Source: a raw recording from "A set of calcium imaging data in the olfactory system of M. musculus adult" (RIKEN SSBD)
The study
In vivo two-photon GCaMP imaging of the adult mouse olfactory system (sensory neuron cell bodies, their axon terminals in glomeruli, and mitral/tufted cell dendrites and cell bodies), comparing activity during nasal airflow and during odors at several dilutions.

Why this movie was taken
It is trial 3 at airflow rate 50 (probably mL/min) in field posterior2, one of a series of repeated trials at rates including 50, 100, 200 and 300, made to compare activity across flow rates. It shows mitral/tufted cell dendrites in olfactory bulb glomeruli; the GCaMP variant is not recorded. Both panels show the same 509 x 509 µm field. Left: fluorescence, fixed contrast, lightly smoothed. Right: dF/F against the mean of 0-9 s, blurred 4 µm: black no change, red +30%, yellow +80%, white +150% or more, blue -25%, cyan -50%. 104 frames, 0.429 s apart, 3-frame running mean, 0.0 to 44.2 s of a 45 s recording. Stimulus times are not recorded; onset near 13 s is only inferred from sampled trials of the series, and the offset is unknown. No motion or bleaching correction; detector offset not subtracted. Single sniffs cannot be resolved; fast flicker or banding may be aliasing.

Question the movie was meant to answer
Does fluorescence in the mitral/tufted cell dendrites change during nasal airflow at this rate, and if so where, when and in which direction?

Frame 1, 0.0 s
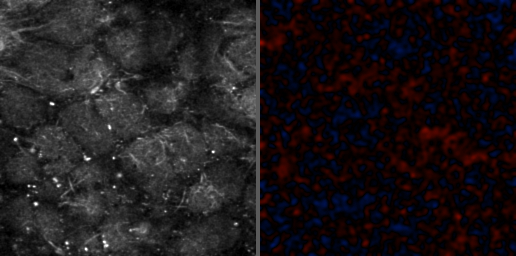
Mitral and tufted cells, the output neurons of the olfactory bulb, send apical dendrites into glomeruli, where each tuft branches into a ball of fine processes. There they receive glutamate from the axons of sensory neurons that express one type of odorant receptor, while periglomerular and short-axon cells provide inhibition within and between glomeruli. GCaMP in the dendrites brightens as calcium enters through voltage-gated channels and NMDA receptors, so it reports excitation summed over many sister cells. Airflow can drive this pathway without added odor: other work shows that many sensory neurons respond to pressure as well as odorants, though trace odors in the air could also contribute. The trial asks which glomeruli this flow excites or suppresses.

For now the network is at rest. Resting GCaMP outlines rounded tufts packed side by side, separated by darker gaps that probably hold juxtaglomerular cells and vessels, with some dendrite branches resolved as bright strands. The scattered intense puncta are probably autofluorescent or indicator-filled deposits. Fluorescence change is a fine mosaic near zero, mostly noise. A weak, broader elevation over the dendrite-rich glomeruli just beyond the field's center could be spontaneous or breathing-linked activity, but slight tissue movement would look similar.

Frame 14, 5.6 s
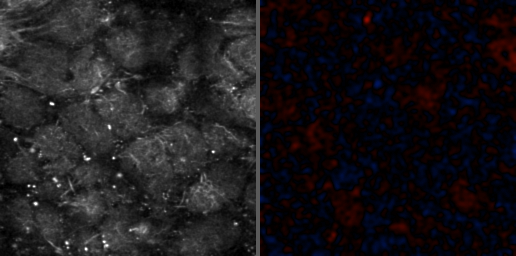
The mitral/tufted network is still at baseline, but individual glomeruli fluctuate weakly and out of step. A tuft edged by puncta rises slightly at 0.9-1.7 s, dips at 3.9 s and is faintly up again at 4.7-5.6 s. The strand-rich tuft dips at 2.6 s and is weakly elevated by 4.7-5.6 s. All these changes stay below about 30% and none is sustained. The broad elevation at 0.0 s had gone by 0.9 s, so it was transient, and part of that region was slightly below baseline at 3.9 s.

Some patches match single tuft outlines while neighbors stay flat, which favors local calcium changes over uniform drift, though small focus shifts could contribute. Sister cells share one receptor channel and are coupled within the glomerulus, so they could rise and fall together. Breathing-driven input, aliased by slow sampling, or spontaneous external tufted cell bursting are probable sources. Resting structure is unchanged, and any airflow response must outlast or exceed this flicker.

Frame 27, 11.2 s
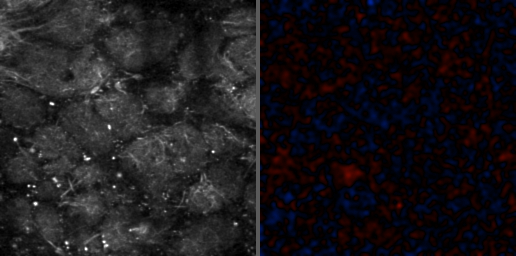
The mitral/tufted network still shows no field-wide response, but single glomeruli now produce clearer, brief calcium events. A rounded tuft just beside the field's center, flat at 7.3 s, brightens by about 7-10% across most of its width by 8.6 s, remains up at 9.4 s and is back near baseline by 10.3 s. A smaller tuft nearer the puncta then rises from 9.4 to 11.2 s, also reaching only about 10%, while the glomerulus beside it is slightly below baseline. The strand-rich tuft dips by about 5% at 9.4 s and has recovered by 10.3 s.

Activity confined to one tuft, with neighbors flat, suggests sister dendrites recruited together, probably by an external tufted cell burst or a stronger breath exciting one receptor channel. Lateral inhibition could explain the neighboring dip, but it is too weak to separate from noise or tissue movement. These events precede the inferred airflow onset near 13 s, so they are probably spontaneous or breathing-driven.

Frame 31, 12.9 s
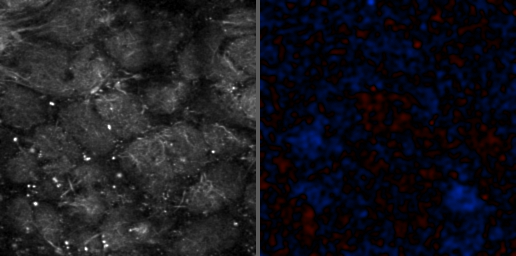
Mitral/tufted dendrites are now changing in opposite directions in different glomeruli, and the decreases are becoming the clearer part of the pattern. The small tuft near the puncta has lost its rise by 11.6 s. From 12.0 s the strand-rich tuft falls below baseline, deepening through 12.9 s until most of its outline is dimmer, still by less than about 25%. A glomerulus on the puncta-rich side dips by 12.4-12.9 s, while a rounded tuft near the field's center is weakly elevated from 12.0 to 12.9 s. Another tuft beside it dips and partly recovers.

A fall confined to one tuft suggests its sister dendrites lost tonic drive, through periglomerular or short-axon inhibition or weaker sensory input; these frames cannot separate the two. Resting shapes hold, so large movement is unlikely, though a small focus shift could add to the faint dimming elsewhere. The dips begin slightly before the inferred onset, and frame averaging blurs timing, so linking them to airflow is only a guess unless they persist.

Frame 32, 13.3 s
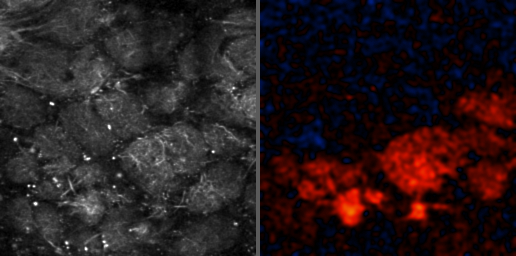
Several glomeruli are now excited almost together, the first response well above the spontaneous flicker and close to the inferred airflow onset. The large dendrite-rich tuft goes from baseline to roughly 20%, locally above 30%, within one frame step. A smaller tuft among the puncta rises more, to about 35-45%, and several neighbors on that side and near the field's edge rise less. Mitral/tufted dendrites are probably depolarized by a synchronous sensory volley, letting calcium in; whether pressure or trace odor drives it is unknown.

A compact structure beside the large tuft also brightens, with a thin extension toward it, and may be an external tufted or other juxtaglomerular cell body with its dendrite. The strand-rich tuft's dip largely disappears, so it was not sustained suppression. Glomeruli in the other half stay near baseline, but the response grades smoothly along the scan direction, so line-by-line scanning probably sampled them before onset, and their silence is not yet selectivity.

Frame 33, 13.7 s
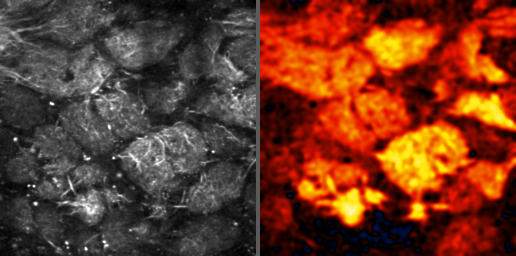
Most glomeruli in the field are now excited, so this is a broad mitral/tufted response rather than activation of a few receptor channels. Tufts in the half that was flat at 13.3 s reach about 40-80%, while the large dendrite-rich tuft climbs to roughly 80% and the tuft among the puncta to about 100%. Their dendrites brighten in place and the gaps between tufts stay dark, which argues for calcium entry rather than movement. The near-simultaneous rise fits a shared sensory volley, perhaps mechanical, amplified by dendritic glutamate release and coupling among sister cells.

The apparent delay between halves is probably scan timing, as suspected, and the three-frame mean stretches the rise, so peak size is not yet readable. Selectivity remains in strength: a glomerulus at one edge barely responds, and a zone beside the puncta-rich tuft is slightly below baseline, perhaps through lateral inhibition, though the dip is weak.

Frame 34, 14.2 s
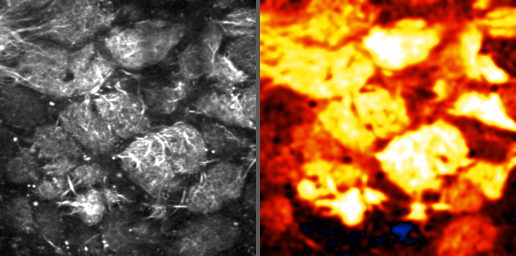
Mitral/tufted excitation is still building across most glomeruli, and calcium has roughly doubled its rise since 13.7 s. The large dendrite-rich tuft reaches about 110-125%, while the puncta-rich tuft and several in the other half approach 150%, the display's limit. Other tufts in that half reach about 70-100%. The large tuft's nearly equal steps since 13.3 s could be one abrupt rise spread by the three-frame mean, so this is not evidence of slow recruitment.

Calcium rises throughout each tuft, as expected if sister dendrites share input and coupling. Most of the small flat holes coincide with the bright puncta, which change far less than the dendrites around them; the puncta are therefore probably autofluorescent deposits with no calcium signal of their own. Gaps near the field's center now rise about 30%, probably from out-of-focus fluorescence or thin dendrites. Responses still differ: some edge glomeruli stay weak, and beside the puncta-rich tuft a compact structure that was bright at rest falls about 12% below baseline. Persisting while its neighbors rise, the dip could reflect lateral inhibition, but tissue moving out of focus or detector undershoot remains possible.

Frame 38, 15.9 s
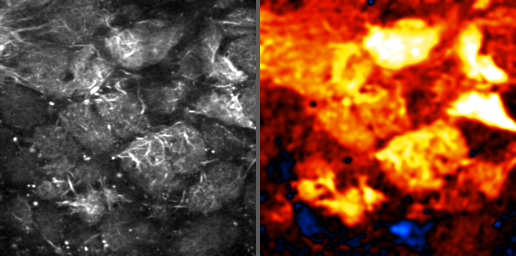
The first mitral/tufted response has peaked and is now decaying, at different times in different glomeruli. Calcium is highest at 14.6-15.0 s, then falls quickly. By 15.9 s the paired tufts near the field's center have dropped from about 130-140% to 50-55%, the large tuft to about 60-70% and the puncta-rich tuft to about 80%. An ovoid tuft and a wedge-shaped one at the edge stay near the display limit. Indicator decay alone should be broadly similar in all tufts, so the late ones probably still receive input, though clipping may hide part of their fall. Sensory adaptation, feedback inhibition of axon terminals or a brief stimulus could end the drive; the offset time is unknown.

Suppression spreads meanwhile. The dip beside the puncta-rich tuft deepens to about 26%, but there a compact structure, bright at rest, has faded, while a curved dendrite unseen at baseline appears at the ovoid tuft, so a focus shift competes with inhibition. Two other tufts, one at the edge from 14.6 s and another by 15.9 s, fall by less than 10%. They dim as their excited neighbors also dim, so detector undershoot is unlikely; lateral inhibition through periglomerular or short-axon cells, or lost tonic input, fits better.

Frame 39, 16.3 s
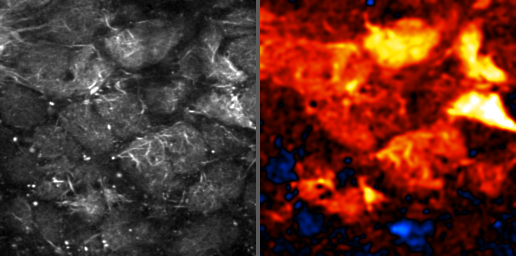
Mitral/tufted calcium is falling in nearly every excited glomerulus, so the shared drive has probably weakened or ended. The large dendrite-rich tuft drops from about 60-70% to 30-35%, the paired tufts near the field's center to about 20-27%, and most of the puncta-rich tuft to about 35%. The ovoid tuft now falls from the display limit to about 80-85%, so part of its apparent persistence was clipping over a higher peak. Only the wedge-shaped tuft stays near the limit, and it may still receive input.

Inside the large tuft, thick dendrite branches stay at about 45%, above the finer processes at about 30%, much as at 15.9 s; diluting out-of-focus light could explain this as well as slower calcium clearance in thick branches. A compact, tapering structure beside the puncta-rich tuft still holds roughly 100% in its brightest part, and its shape fits a juxtaglomerular, perhaps external tufted, cell.

The below-baseline patches persist and one widens, consistent with inhibition or lost tonic drive outlasting the excitation.

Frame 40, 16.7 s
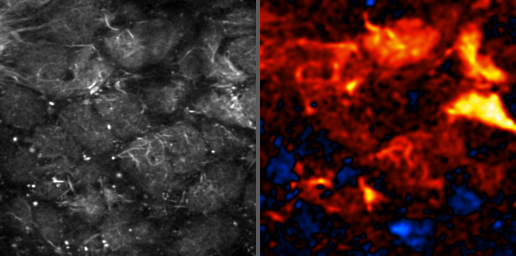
The broad mitral/tufted excitation is nearly over: the paired tufts near the field's center are at about 5-10%, and the large tuft's fine processes are down to about 12%. The ovoid tuft nearly halves to 40-50%. The wedge-shaped tuft finally drops below the display limit, to about 100%, so clipping contributed to its apparent persistence too, though it is still the last to fall.

The large tuft's thick branches fall to about 20%, more than halving in one step as the finer processes do. This nearly parallel decline favors denser signal in the branches over much slower calcium clearance. Two compact, tapering structures among the puncta hold about 65-75%. They may be juxtaglomerular cells that clear calcium slowly or keep firing, but one is brighter and more extended than at baseline, so tissue moving into focus could also sustain it.

Suppression emerges as excitation fades: a tuft beside the large one falls below baseline, and the patch between the large and puncta-rich tufts widens. Outlasting inhibition or lost tonic input could explain both; established dips barely change.

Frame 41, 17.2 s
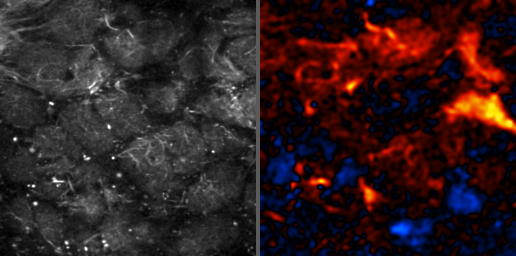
Mitral/tufted calcium is now sliding from excitation into slight undershoot in some glomeruli, while a few structures are still decaying. The ovoid tuft drops from 40-50% to about 25%, and the wedge-shaped tuft from about 100% to 60-70%, still the last to recover. Tufts near the field's center, among them ones recently excited, are now patchily below baseline, as is a small rounded tuft near the edge. These new dips are shallow, and a field-wide downward drift could contribute, but outlasting inhibition or a brief loss of tonic input is plausible. The strand-rich tuft's dip is deeper, about 13% across its outline.

A curved, thick dendrite crossing the ovoid tuft stays at about 45-55% as the surrounding fine processes fade. It was not visible before the response, and the tissue now sits slightly shifted sideways, by under a micrometer, so it may have moved into focus; lingering calcium in one cell could add to it. Its persistence is therefore weak evidence for slow clearance. The compact, probably juxtaglomerular structures also decay slowly, and the deeper suppressed patches persist with little change.

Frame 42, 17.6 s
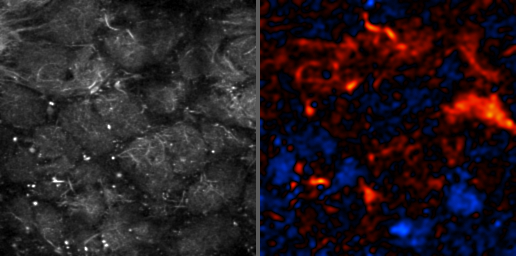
Mitral/tufted calcium is still clearing from the last excited glomeruli, while those that recovered first slip further below baseline. The wedge-shaped tuft falls from about 60-70% to 30-40%, and the ovoid tuft to about 15%. Now that both are off the display limit, the wedge-shaped tuft is losing roughly 40-45% per step, as the ovoid tuft did from 16.3 to 17.2 s. It therefore clears at a similar rate but starts its fall about 0.7 s later, which fits sensory drive lasting longer in its receptor channel better than slower calcium clearance.

The shallow dip now fills more of the paired tufts near the field's center, and a tuft on the puncta-rich side joins it. This order, with early-recovering tufts undershooting while later ones remain elevated, fits inhibition or lost tonic input exposed as excitation fades, though slight field-wide dimming could add to it. The deeper suppressed patches hold steady. The curved dendrite at the ovoid tuft and the compact structures among the puncta still stay well above their surroundings.

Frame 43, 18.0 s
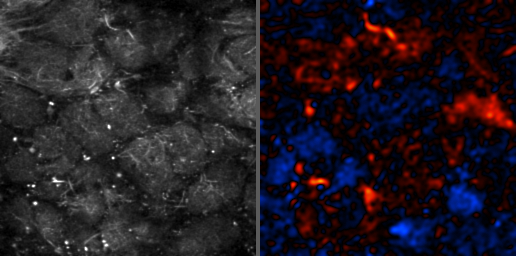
Mitral/tufted calcium keeps clearing from the last excited glomerulus, while the undershoot spreads through tufts that recovered earlier. The wedge-shaped tuft falls from 30-40% to about 20%, losing somewhat over 40% in one step, so its decline continues at the ordinary rate without a new burst. Below-baseline areas fill more of the paired tufts near the field's center, the small rounded tuft near the edge and a tuft on the puncta-rich side, all by roughly 5-10%. Outlasting inhibition or reduced tonic input fits, though field-wide dimming could contribute; the deepest patches hold steady at about 14% in the strand-rich tuft and 23% at the compact structure.

A long, curved dendrite near the edge roughly halves, to 10-15%, while the dendrite at the ovoid tuft and the compact, probably juxtaglomerular structures decline only slightly. Thickness alone does not explain that persistence: the processes may belong to cells still firing, or shifted tissue may hold their signal up.

A tuft near the edge on the puncta-rich side, slightly suppressed at 15.9 s, has meanwhile crossed baseline and is now almost 10% above it.

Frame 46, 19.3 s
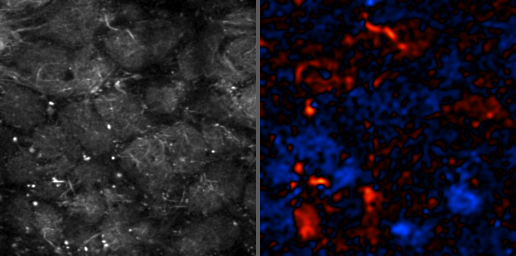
A single glomerulus becomes active as the field-wide response finishes clearing. A tuft near the edge on the puncta-rich side, which barely joined the first volley and dipped about 8% below baseline at 15.4-16.3 s, climbs from about 10% at 18.0 s to 20%, locally 30%, at 19.3 s across most of its outline, while neighboring tufts stay flat or below baseline. Its sister mitral/tufted dendrites are probably recruited together by rebound from inhibition or slowly growing sensory input. The same tuft dips and climbs at the same times in the other three trials at this rate, so the rise is locked to the stimulus; a chance external tufted cell burst is unlikely.

The wedge-shaped tuft falls from about 20% to 7%, now more slowly, which resembles residual calcium clearing rather than new drive. Shallow undershoot persists in the paired tufts, and the deepest suppressed patches barely recover, so reduced drive may outlast the excitation. The curved dendrite at the ovoid tuft declines only slowly, making simple calcium clearance less likely than continued firing or a small tissue shift.

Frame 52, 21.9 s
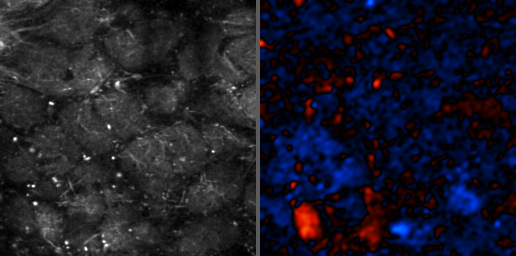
The single late-activated glomerulus is now sustaining its activity. The edge tuft on the puncta-rich side climbs from about 20% to 30%, locally above 35%, by 20.6 s and holds there through 21.9 s across its outline, outlasting the brief pre-response events. Its sister mitral/tufted dendrites probably receive continuing, channel-specific drive. The same plateau, at about 35-40%, appears in the other three trials at this rate, so it belongs to the stimulus response, though sensory input and circuit rebound remain alternatives. A nearby tuft rises to about 13% by 20.6 s and stays there, so recruitment remains local.

The curved dendrite at the ovoid tuft and a compact structure by the puncta fade together from 20.6 to 21.5 s, and their resolved shapes largely vanish from the fluorescence image. Separate cells are unlikely to stop firing in step, so tissue moving in and out of focus explains their persistence best.

The paired tufts' shallow dip eases by 20.6 s and returns by 21.9 s, amid faint widespread dimming. The most suppressed patch near the edge holds steady, so reduced drive or displacement could underlie it.

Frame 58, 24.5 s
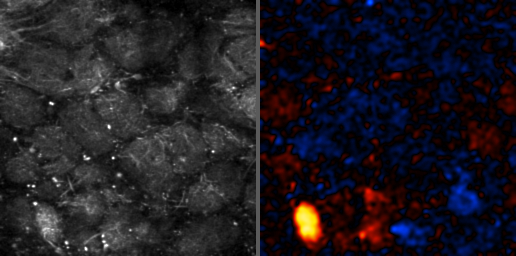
The late-activated edge glomerulus has switched from holding its activity to a second, stronger rise, now well beyond the pre-response events. Calcium in its mitral/tufted dendrites creeps from about 30% to 40% by 23.2 s, then accelerates from 23.6 s to about 90%, locally above 100%, at 24.5 s. The whole tuft brightens within an unchanged outline, so sister dendrites share the drive. The same step comes at 23.6-24.5 s in every other trial checked, and in a trial at rate 200 the excitation sustained in other tufts collapses just then. Airflow therefore probably stops near 23.3 s, and this looks like an offset response, perhaps release from inhibition; in other work some glomerular-layer neurons answer odor offset [PMC3578271].

Other tufts on the puncta-rich side lose their shallow undershoot from 23.6 s, and several, including some across the field, rise to about 5-8% by 24.5 s, as shared release from suppression predicts. The compact structure begins to recover, from 26% to 19% below baseline, while the strand-rich tuft barely changes at -12%. Lasting inhibition, lost tonic input or displaced tissue could explain them.

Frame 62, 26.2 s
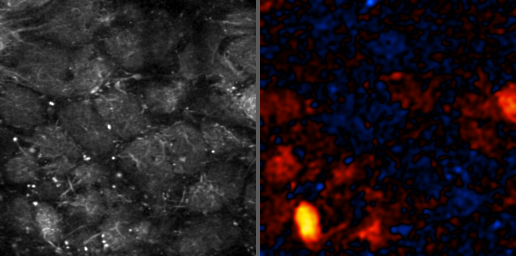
Mitral/tufted excitation now involves a scattered few glomeruli, while the strongest one has passed its peak. The late-activated edge tuft is highest at 24.9 s, near 95%, and has fallen to about 80% by 26.2 s. A tuft at the opposite edge, slightly suppressed until about 23.6 s, climbs from about 13% at 24.9 s to nearly 40%, and one among the puncta reaches about 23%. A smaller neighbor peaks near 17% at 25.3-25.7 s, then eases.

Glomeruli between these active ones stay flat, so excitation is not moving outward from the first tuft. Most of these late rises repeat at the same time in the other trials at this rate, so they probably share one trigger, the end of airflow, to which receptor channels respond with different strengths and delays. Because several were below baseline beforehand, release from inhibition or rebound fits.

The two deepest suppressed patches now shrink: the strand-rich tuft recovers from about -11% to -6%, and the compact structure from -16% to -8%. This reversal argues against permanent displacement and fits fading inhibition or returning tonic input, although tissue drifting back into focus remains possible.

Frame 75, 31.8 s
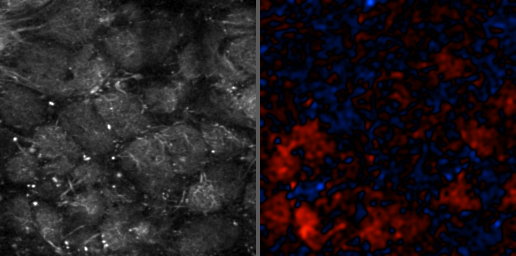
The strongest mitral/tufted response is now winding down while weaker excitation persists in other glomeruli. Calcium in the late-activated edge tuft falls from about 80% at 26.2 s to 50% by 27.9 s and 20-25% by 31.8 s. Tufts in the first response halved within about half a second, so indicator clearance alone should not take this long; its shared drive is probably waning gradually. The tuft at the opposite edge stays near 30-35% until 28.3 s, then drops to about 12%.

Other glomeruli follow their own courses. A tuft beside the puncta rises to about 17% by 27.9 s and largely holds there, while an edge tuft above it fades toward baseline. This favors channel-specific inputs over one synchronous volley. The strand-rich tuft, still about 4% below baseline at 29.2 s, rises to about 9% above it at 31.8 s, so its long suppression has ended, perhaps with returning tonic input; its strands also sharpen, so a focus shift may contribute. The compact structure recovers over the same seconds.

A small tuft among the puncta falls to about 10% below baseline from 26.6 s and stays there.

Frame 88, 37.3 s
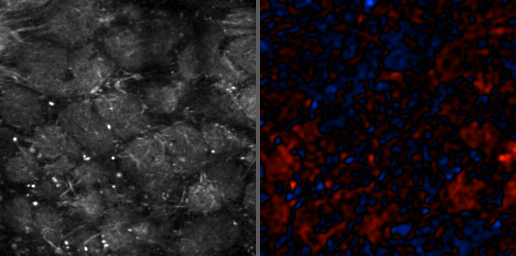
Mitral/tufted activity is settling toward baseline, and the glomeruli return on separate schedules. The late-activated edge tuft falls from about 20-25% to 10% by 33.5 s and is below 10% by 35.6 s, ending its prolonged episode. As it fades, the adjacent tuft at the edge briefly rises from about 11% to 20% at 33.9 s, then declines slowly. Two tufts above hold about 12% until 35.6 s, and one of them weakens to about 5% by 37.3 s. These staggered declines suggest channel-specific drive waning, probably sensory input or local bursting, with no new synchronous volley.

The small tuft among the puncta stays about 5-9% below baseline, a lasting mild decrease that could be reduced drive or displaced tissue. Nearby, the compact bright structure fades again, lying about 13% below baseline from 34.3 to 36.5 s, then begins to recover. A bright spot at the opposite edge flickers over the same seconds. A focus shift may explain both better than inhibition or firing. The strand-rich tuft stays 5-10% above baseline, so it is no longer suppressed.

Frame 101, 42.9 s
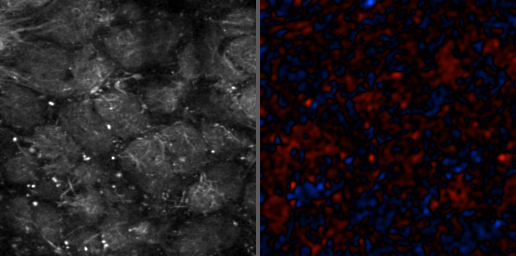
The mitral/tufted network has largely returned to its resting regime, with brief, local calcium events. A rounded tuft beside the puncta rises to about 13% across most of its width at 38.2-38.6 s, falls to about 4% at 39.5 s, peaks again at about 16%, locally 20%, at 41.2 s and is nearly down by 42.9 s. An edge tuft reaches about 13% alongside it at 41.2 s, so these two receptor channels may share input or respond to the same deeper breath, while most other glomeruli stay near baseline. The two peaks are only slightly larger than the pre-response events and do not recur at these times in the other trials at this rate, so spontaneous external tufted bursting or breathing is more plausible than airflow.

Between them, a small tuft stays about 7-9% below baseline throughout. Lateral inhibition is possible, but the dip does not track its neighbors' firing; lost tonic drive or a focus shift could also hold it down. The puncta stay in place, making new sideways movement unlikely.

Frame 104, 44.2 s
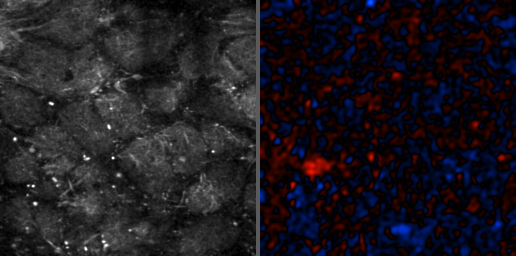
Mitral/tufted cells are back in their resting regime, and the recording ends as one more small glomerulus becomes active. A compact tuft among the puncta, near baseline at 43.3 s, starts rising at 43.8 s and reaches about 20-25% by 44.2 s, while the tuft beside it stays about 6% below baseline. Its sister dendrites were probably recruited by a local external tufted burst or a breath; its peak may lie beyond the movie. The weak elevations in the rounded tuft and edge tufts largely clear, so this is not a shared volley.

The compact structure farther along the puncta-rich side dims again, to about 16% below baseline, and also fades in the fluorescence image, so a focus shift is as likely as lost firing.

Across the trial, broad excitation peaked at 14.6-15.0 s, patchy decreases followed until about 24 s, and a second set of channel-specific rises began near 23.6 s. The first volley and the second rise recur at nearly the same times in the other trials at this rate, so both are locked to the stimulus and probably mark airflow onset and offset. Without logged stimulus times or a no-flow trial this remains an inference.

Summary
Mitral and tufted cells collect sensory input in glomeruli, each serving one receptor type, while local interneurons inhibit them. GCaMP reports calcium summed over the dendrites in each tuft. Until about 13 s the network rested, with brief single-glomerulus fluctuations of about 10% or less. At 13.3 s many tufts brightened almost together. By 13.7 s most were excited, and calcium peaked at 14.6-15.0 s, exceeding 150% in several. A shared sensory volley probably drove this. Most tufts had largely recovered by 17.2 s, when a wedge-shaped glomerulus still held 60-70% and patches elsewhere lay below baseline until about 24 s. One edge glomerulus, slightly suppressed during the volley, climbed from about 17 s, held near 30%, then rose abruptly from 23.6 s to about 95% at 24.9 s, fading below 10% by 35.6 s. A few others rose weakly after the same moment. Local events of about 10-25% continued to the end. The onset, the decreases and the late rises all recur in the other three trials at this rate.

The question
Yes: dendritic fluorescence increases across most glomeruli from 13.3 s, peaks at 14.6-15.0 s and largely recovers by 17.2 s. The 13.7 s frame shows how widespread the rise is, with resting outlines retained, and the weak edge glomeruli show that strength varies. A second, local set of increases starts near 23.6 s, clearest at 24.5 s. Decreases of roughly 5-15% fill some tufts between, as at 17.2 s; they repeat across trials, though flow-locked tissue movement could contribute. Single trials at rates 100 and 200 start at the same time with a similar peak, clipped by the display, but the excitation lasts longer: near 20 s the mean over responsive areas is about 0% at rate 50, 11% at 100 and 32% at 200, and at 200 it collapses near 23.5 s. Airflow is therefore the probable cause, lasting from about 13 to 23 s. Without logged times or no-flow trials, pressure cannot be separated from trace odor, and one trial per higher rate only suggests rate dependence.

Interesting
1. The edge glomerulus that dominates at 24.5 s behaves like an offset responder. It dips about 8% during the volley and jumps at 23.6-24.5 s in every trial checked; at rate 200 it stays about 10% below baseline until then. I am confident it is stimulus-locked, less so of the mechanism: release from inhibition, rebound firing or returning sensory input. Varying flow duration while imaging glutamate release there would test this.

2. The wedge-shaped glomerulus is the last to fall, about 0.7 s after the ovoid tuft, but then clears at a similar rate. It also stays strongly active throughout the flow at rates 100 and 200. Longer sensory input or weaker presynaptic inhibition is therefore more likely than slow calcium clearance. Imaging sensory axon calcium there, with and without GABA-B blockade, would help separate these.

3. The strand-rich tuft joins the volley, then lies about 14% below baseline until about 24 s in every trial at this rate, whereas at 200 it dips only after flow ends. That favors lost drive or inhibition over random drift. Glutamate imaging elsewhere found that suppressed mitral/tufted calcium nearly always accompanies reduced glutamate, with little evidence for lateral inhibition [PMC8059884]. Confidence is moderate, and low for the deeper dip nearby, where a compact bright structure fades as unfamiliar dendrites appear. A calcium-insensitive marker would exclude movement.

